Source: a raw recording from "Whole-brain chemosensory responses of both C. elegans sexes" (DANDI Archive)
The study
The authors hold adult C. elegans hermaphrodites and males in a U-shaped microfluidic trap, flow food, pheromone, odour, salt, osmotic and toxic cues past the nose in random order (15 s each, then 45 s of buffer), and compare chemosensory responses across the brain between the sexes.

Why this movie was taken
It is one recording of many in that collection, not chosen for what it shows, and may be uneventful. It films one adult male (20220701_m1, NeuroPAL strain with GCaMP6s in all neuronal nuclei). 450 mM NaCl is delivered from 15.4 to 30.5 s, its first presentation in this recording, with buffer before and after. Left panel: whole field, head on the left (nose up), tail on the right, mid-body out of view; green is GCaMP6s (brighter means more calcium), magenta a calcium-insensitive red marker of neuronal nuclei. Right panel: the same head enlarged 2x, GCaMP6s alone in gray. Small specks along the body can be gut autofluorescence. Spinning-disk volumes, maximum projection of 23 planes, so depth is lost; 160 frames, about 0.38 s apart, 0 to 59.77 s. Left-panel pixels are 0.4 µm. Contrast is fixed; motion and bleaching are uncorrected. The picture may be rotated or mirrored. Individual neurons are not labelled.

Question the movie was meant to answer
Does calcium in head or tail neurons change around the high-salt delivery, and if so where, when and in which direction?

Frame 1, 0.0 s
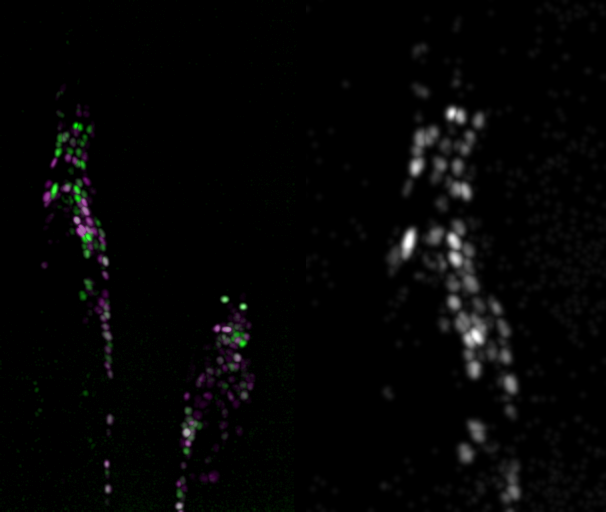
This adult male's nervous system is caught in buffer, about 15 s before salt, with uneven signal across its neurons. Because the indicator sits in nuclei, each spot is one or more overlapping cell bodies, and the nearly empty band across the head is probably the nerve ring, where the neurites synapse. Anterior ganglia lie noseward of it; behind it sit the crowded lateral and ventral ganglia, then the single-file motor neurons of the ventral cord. The tail holds a dense population, as expected of a male, whose extra neurons serve the rays, hook and spicules used in mating.

In other work, amphid endings at the nose sense salt: ASEL responds to rises and ASER to falls, while ASH drives avoidance of dangerously high salt and responds strongly at 300 to 500 mM (PMC8429449). Interneurons pass these signals to motor circuits. A 450 mM step could therefore engage both salt sensing and avoidance, with separate responses at onset and removal.

Now a few head nuclei, including an elongated one just behind the gap and a posterior cluster, outshine their neighbours in the signal assigned to GCaMP6s, while many tail nuclei show mainly the one assigned to the red marker, except a bright pair at the tip and a nearby cluster. One frame cannot separate ongoing activity from differences in expression or depth overlap, nor show which of the two signals follows calcium, so this is only the baseline.

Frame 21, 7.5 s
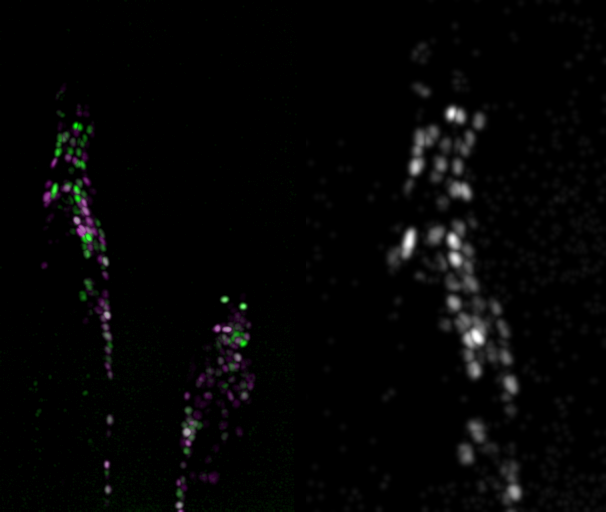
One motor-region neuron changes its calcium before any salt arrives. In the anterior ventral cord, at the rear of the imaged head region, a nucleus that began dim and merged with its neighbours brightens between about 3 and 6 s into a compact spot, roughly doubling, and then holds. Neighbouring nuclei keep their positions, so this is probably a real calcium rise rather than movement. In other work, ventral cord motor neurons stay active in immobilised worms as the forward and backward motor programs alternate, so this cell may be following such an internal switch; its identity is unknown.

The signal assigned to the calcium-insensitive red marker doubles in the same nucleus, in step with the one assigned to GCaMP6s. An inert protein in a stationary nucleus should not do that. The two signals are therefore mixed, or possibly exchanged, and the marker cannot serve here as a steady reference.

The rest of the head and the tail show no other clear rise. The elongated nucleus behind the ring, the posterior cluster and the tail-tip pair all stay bright, which suggests sustained calcium or strong static label rather than brief transients. Because this cord cell rises in buffer, its brightness alone cannot count as a salt response later.

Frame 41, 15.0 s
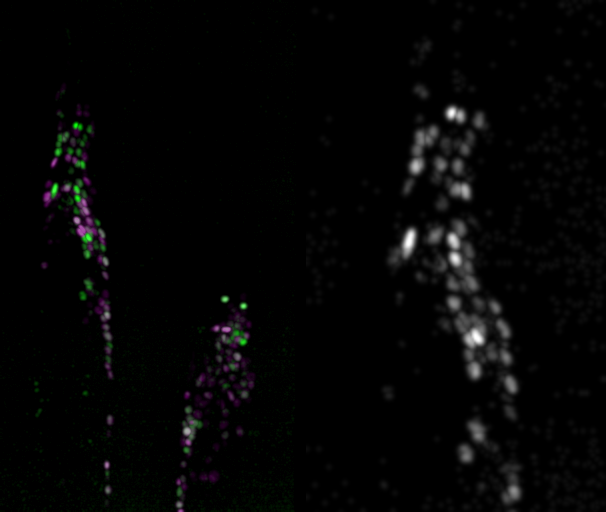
The cord motor neuron that brightened earlier now loses its calcium again, still in buffer, so its activity is a self-contained transient of roughly ten seconds and not a response to salt. Its nucleus stays bright for a few seconds, then fades gradually without leaving its place, and by 15 s it is dimmer but still above its starting level. The signal assigned to the red marker fades along with it, again behaving like a calcium signal. A cord nucleus farther back seems to dim as well. Meanwhile, a nucleus in a short chain farther forward, alongside the bright posterior head cluster, brightens from about 9 s onward, by more than half. Opposite changes in cells so close together cannot come from bleaching alone. They would fit a shift between internally generated motor states, though these cells are unidentified and the link is a guess.

The elongated nucleus behind the ring, the anterior ganglia and the tail-tip pair show no clear response. Salt arrives about 0.4 s after this frame, so the pre-stimulus baseline is quiet in most cells but drifting in the motor region.

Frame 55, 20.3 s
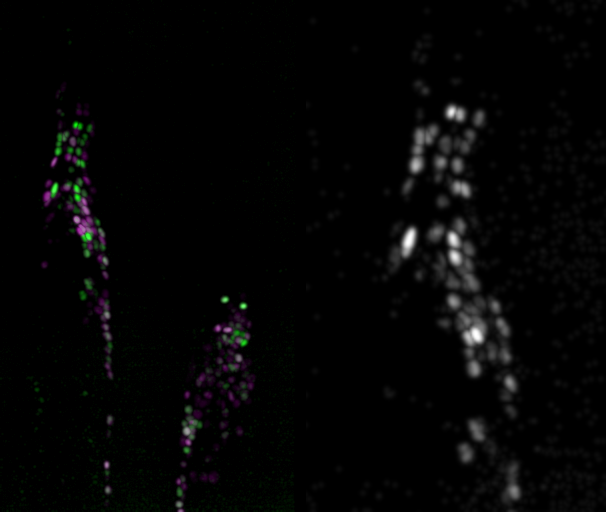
Salt reaches this male's nose and several head neurons respond within one to two seconds. A small nucleus behind the nerve ring, between the elongated nucleus and the main lateral column, starts from almost nothing at about 16.5 s, rises roughly tenfold by 18.8 s and is already falling. A second, in the lateral column ahead of the posterior cluster, starts near 17.3 s and is close to a peak almost four times its baseline. A third, in the middle of the anterior ganglia, starts near 16.5 s and about doubles. A fourth, just behind the ring, goes the other way and loses nearly a fifth of its signal from about 16.5 s.

These changes are largest in the signal assigned to the red marker but appear in step in the one assigned to GCaMP6s. No inert marker would rise tenfold in a stationary nucleus, so these are almost certainly calcium responses. Several of the brightest nuclei in the GCaMP6s signal, such as the elongated one, barely change and probably carry mostly static label.

In other work, ASEL and ASH are excited by salt rises of this size (PMC8429449). The two risers behind the ring lie where amphid cell bodies could be, though their identities are unknown. The cord motor neuron keeps fading. A dim tail nucleus also dips, but the tail shifts slightly around onset, so it does not count as a response.

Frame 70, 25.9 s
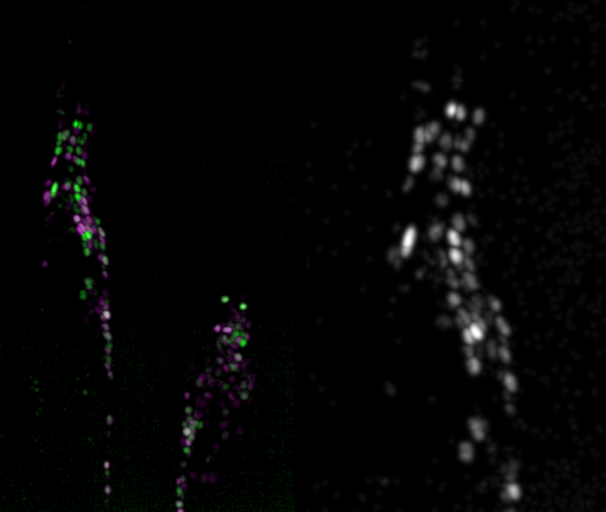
The salt-excited head neurons adapt while salt is still flowing. The small nucleus behind the nerve ring has fallen most of the way to baseline within about seven seconds of its peak. The nucleus ahead of the posterior cluster has lost over a third of its peak brightness but remains well above baseline. The anterior-ganglion nucleus declines only slightly and stays about twice as bright as before salt. The first cell is therefore phasic, marking the change more than the level, while the other two keep some record that salt is present. The nucleus just behind the ring that was suppressed at onset creeps back up.

Meanwhile, a motor-region neuron in the anterior ventral cord raises its calcium again, about 8 to 10 s into the salt. Its nucleus becomes compact and bright mostly over the last two to three seconds. By position it is probably the same cell that rose and fell in buffer. A second, similar rise fits recurring internal motor activity better than a direct salt response, although salt could have altered its timing through the motor circuit; one recurrence cannot settle this.

The elongated nucleus, its bright counterparts behind the ring and the tail-tip pair show no clear change. The response to salt is thus confined to a few head cells rather than widespread.

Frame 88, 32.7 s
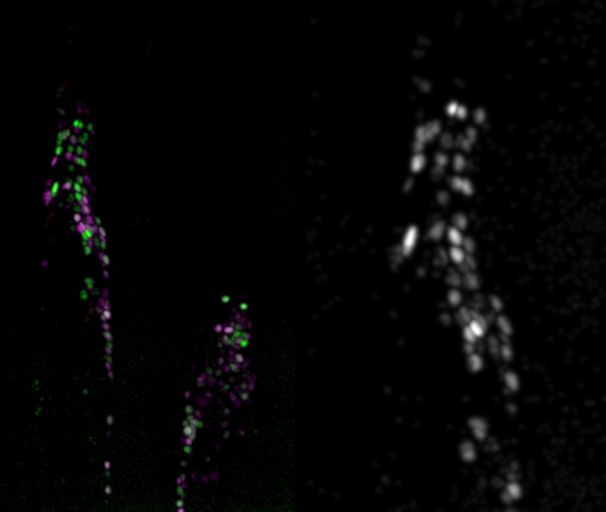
Salt leaves at 30.5 s, and within about 1.5 s this male's head begins to show off-responses. The nucleus just behind the nerve ring that was suppressed at onset had crept back to its pre-salt level by removal; from about 32 s it jumps further, by roughly a sixth, in both signals. It behaves as an off-type cell, inhibited by salt and released by buffer. The anterior-ganglion nucleus that salt had excited drops at the same time, as an on-type cell should. The other two salt-excited nuclei had already largely decayed before removal. In other work ASER is excited when salt falls, but none of these cells can be named.

The two bright nuclei across from the elongated one dim by less than ten percent around removal. The head also shifts slightly noseward and then sideways in these seconds, so a change in focus could explain that small loss.

The anterior cord motor neuron stays bright from salt into buffer. Its activity does not switch off with the stimulus, which fits internal motor activity better than salt drive. The tail shows no clear off-response.

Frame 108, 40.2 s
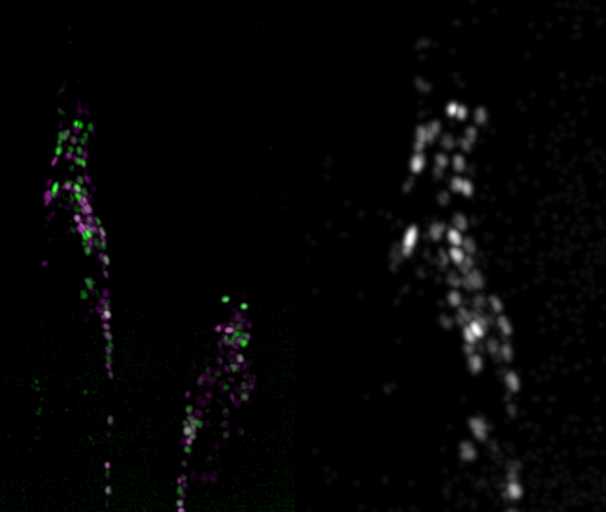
The return to buffer is followed by slower changes behind the nerve ring. A nucleus overlapping the noseward member of the bright pair, which had been drifting down during salt, begins to climb at about 32.7 s and has more than doubled by now. It shows only in the signal assigned to the red marker, probably because the brighter static label of its neighbour hides it in the other one. Farther back in the lateral column, another nucleus rises by about half from roughly 36 s, in both signals. Their timing suggests off-type activity, either sensory release as salt falls or an interneuron response downstream of it; spontaneous activity cannot be excluded from one presentation.

The off-type cell just behind the ring peaks about 2 to 5 s after removal and eases back. The anterior-ganglion nucleus excited by salt keeps decaying toward baseline, and the one ahead of the posterior cluster is back there.

The elongated nucleus and the tail-tip pair show no matching change, so the late response is again confined to a few head cells. The anterior cord motor neuron remains bright well into buffer, showing that its activity is not tied to the presence of salt.

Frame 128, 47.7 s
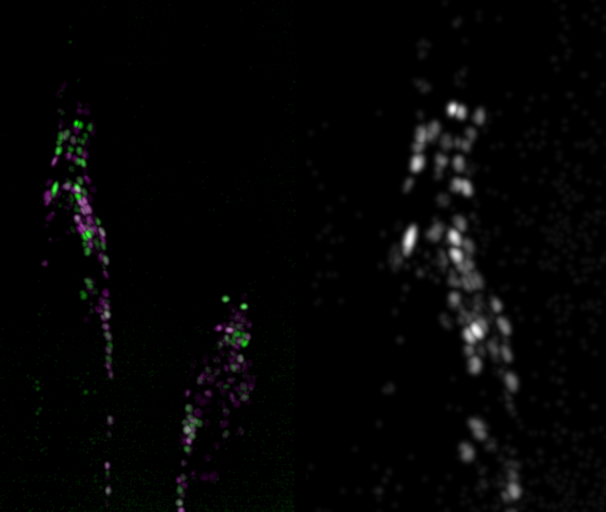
The anterior cord motor neuron lets its calcium decline from about 43 s, some 12 s after salt removal. Its nucleus stays bright for the first few seconds of this interval, then loses roughly a quarter to a third of its signal and blends with its neighbour just ahead. The signal assigned to the red marker falls with it, so this is probably calcium leaving the nucleus rather than the cell leaving focus. The fall ends a second bout that began during salt and outlasted it by more than 10 s. The earlier bout rose and fell entirely in buffer, so this pattern still fits recurring motor activity better than salt drive, although salt might have prolonged this one.

Behind the nerve ring, the nucleus overlapping the bright pair goes on rising and levels off near 46 s, more than three times its level at removal. The lateral nucleus that rose after it peaks near 45 s. These slow plateaus are too long for a simple sensory transient and may reflect interneurons settling after the cue has gone. The elongated nucleus and the tail-tip pair show no clear change, and the salt-excited nuclei are at or near baseline.

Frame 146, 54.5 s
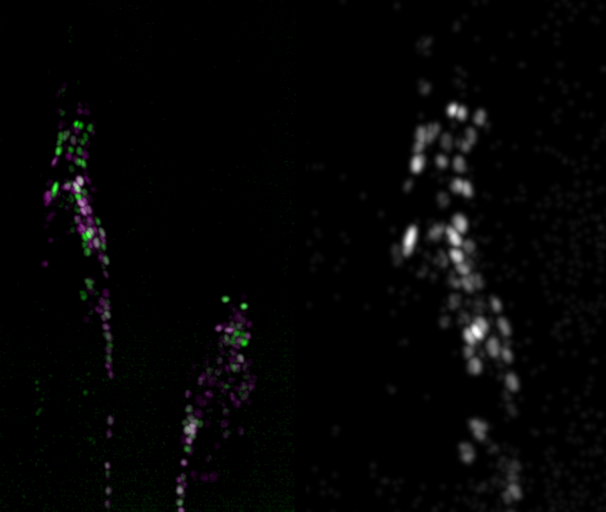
Neurons in both head and tail change together from about 53 s, some 22 s after salt removal, with no cue change to explain it. In the head, the nucleus just noseward of the bright pair behind the nerve ring begins to gain calcium, as do one farther along the lateral column, one in the posterior cluster and one between that cluster and the cord. In the tail, three nuclei rise in the same second: one in the ventral cluster where the cord enters the tail, probably the pre-anal ganglion, and two in the cord just ahead of it. A head nucleus ahead of the posterior cluster falls at the same moment, losing over a third of its signal.

Simultaneous rises at opposite ends of the body, with an opposing fall, rule out a local twist or focus shift. In other work, AVA command interneurons run the length of the cord and contact the backward (A-class) motor neurons (PMC5780044), so this may be the start of a backward motor state. The cells' identities are unknown.

The anterior cord motor neuron keeps losing calcium until it is barely brighter than its forward neighbour, so its second bout is ending. The elongated nucleus and the tail-tip pair take no part.

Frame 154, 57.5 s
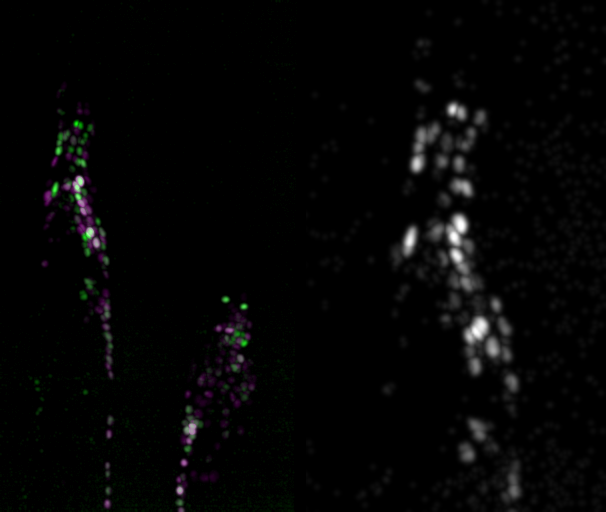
The coordinated change develops into a sustained, body-wide switch, about 27 s after salt removal and still in buffer. The nucleus just noseward of the bright pair behind the nerve ring climbs fastest between about 54 and 56 s, to more than four times its earlier level, and now matches the pair. A nucleus in the posterior head cluster rises to rival its bright neighbour, and the one behind it gains about fourfold. In the tail, the nucleus in the probable pre-anal ganglion and two in the nearby cord follow the same course, and two previously dim nuclei in the head-side ventral cord switch on a second or two later.

Other cells move the opposite way. The nucleus ahead of the posterior cluster, several anterior-ganglion nuclei, including an elongated one at the front edge of the ring, the chain beside the cluster and a cord nucleus between the two newly bright ones all lose signal. All keep their positions, so the antagonism is real.

In other work, AVA-type and RME-type neurons form opposed, long-lasting groups tied to backward and forward states, and shift tens of seconds after a cue changes (PMC13661047). This may be such a switch, though the cells are unidentified. Its lateness makes a direct sensory off-response unlikely but leaves room for a delayed influence of salt.

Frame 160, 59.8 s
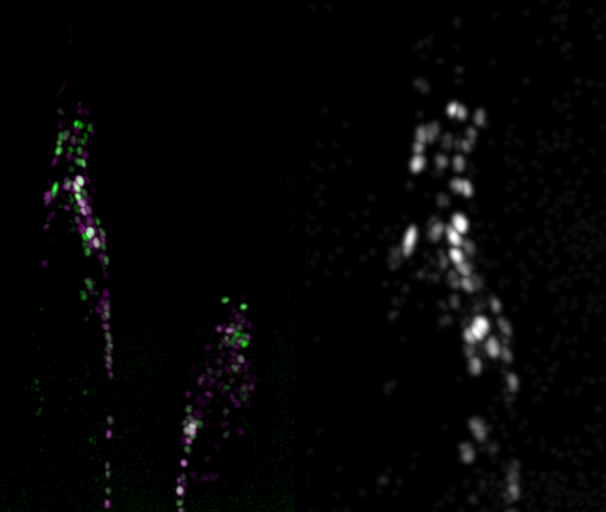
The neurons that switched on together in head and tail hold their calcium high as the recording ends. The nucleus just noseward of the bright pair still matches that pair, the risen nucleus in the posterior cluster still rivals its neighbour, and their partners in the tail and cord stay bright or still climb, with no decay over more than two seconds. The opposing cells remain low. A plateau fits a lasting internal state, such as the backward motor state suggested earlier, better than a brief sensory transient, although slow nuclear calcium would also prolong the signal and a saturated display hides further change. The anterior cord motor neuron stays low. The elongated nucleus and the tail-tip pair have only faded slowly over the minute, as bleaching would do.

Over the minute, this male answers salt with a small set of head neurons: three rise within two seconds of arrival, one falls, and at least one is released after removal, followed by slower rises nearby. No tail neuron follows salt arrival or removal convincingly. The largest change, the late body-wide switch, is not locked to the cue and is probably internal, though one presentation cannot exclude a delayed influence of salt.

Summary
In this system, amphid neurons sense cues at the nose and pass signals through interneurons to motor neurons; nuclear GCaMP6s reports each cell's calcium, with some delay. In buffer, one anterior ventral cord neuron, probably a motor neuron, rose between about 3 and 6 s and then faded slowly. High salt (15.4 to 30.5 s) excited three head nuclei within one to two seconds: one behind the nerve ring rose about tenfold and adapted within seconds, one ahead of the posterior cluster rose almost fourfold, and one in the anterior ganglia doubled and stayed raised. A fourth, just behind the ring, fell, recovered during salt, and rose further about 1.5 s after removal. Two other nuclei behind the ring rose slowly from about 33 and 36 s. The cord neuron had a second bout from about 23 s, outlasting salt and declining from about 43 s. From about 53 s, neurons in head, tail and cord rose together while others fell, and they held to the end, which fits a change of motor state.

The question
Yes for the head; no convincing response in the tail. At arrival, three head nuclei rise and one falls from about 16.5 to 17.3 s (20.3 s frame). After removal, the suppressed one and two neighbours rise from about 32 to 36 s (32.7 and 40.2 s frames), while the raised anterior one falls. The largest change, from 53 s, involves head and tail but is not locked to salt.

One caution governs this answer. The responses are strongest in the signal assigned to the calcium-insensitive red marker, and weaker, hidden or absent in the one assigned to GCaMP6s. A marker in stationary nuclei should not change tenfold, and the same happens in other worms of this collection, so the two signals are probably exchanged or strongly mixed. The enlarged head view mostly shows steady label, which is why the salt responses are easy to miss there. Cells are unidentified, depth is lost and there is one presentation, so ASE and ASH cannot be named.

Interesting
1. The late switch pairs sustained rises in head, tail and cord with falls in other head and cord cells. It could be entry into a backward state driven by command neurons such as AVA. I am confident of the opposed changes, unsure of the identities. NeuroPAL identification and silencing AVA would test it.

2. The salt-excited cells adapt at different rates, from a few seconds to longer than the stimulus. The fast one could report change and the slow one level. I am fairly confident of the time courses, less of the roles. Steps of different length and size, in identified ASEL, ASER and ASH, would test it.

3. The anterior cord neuron had two bouts, the second longer and overlapping salt. Salt might prolong an ongoing motor state rather than trigger it. The bouts are clear, but the link is a guess. Comparing bout lengths across many salt and buffer-only trials would test it.

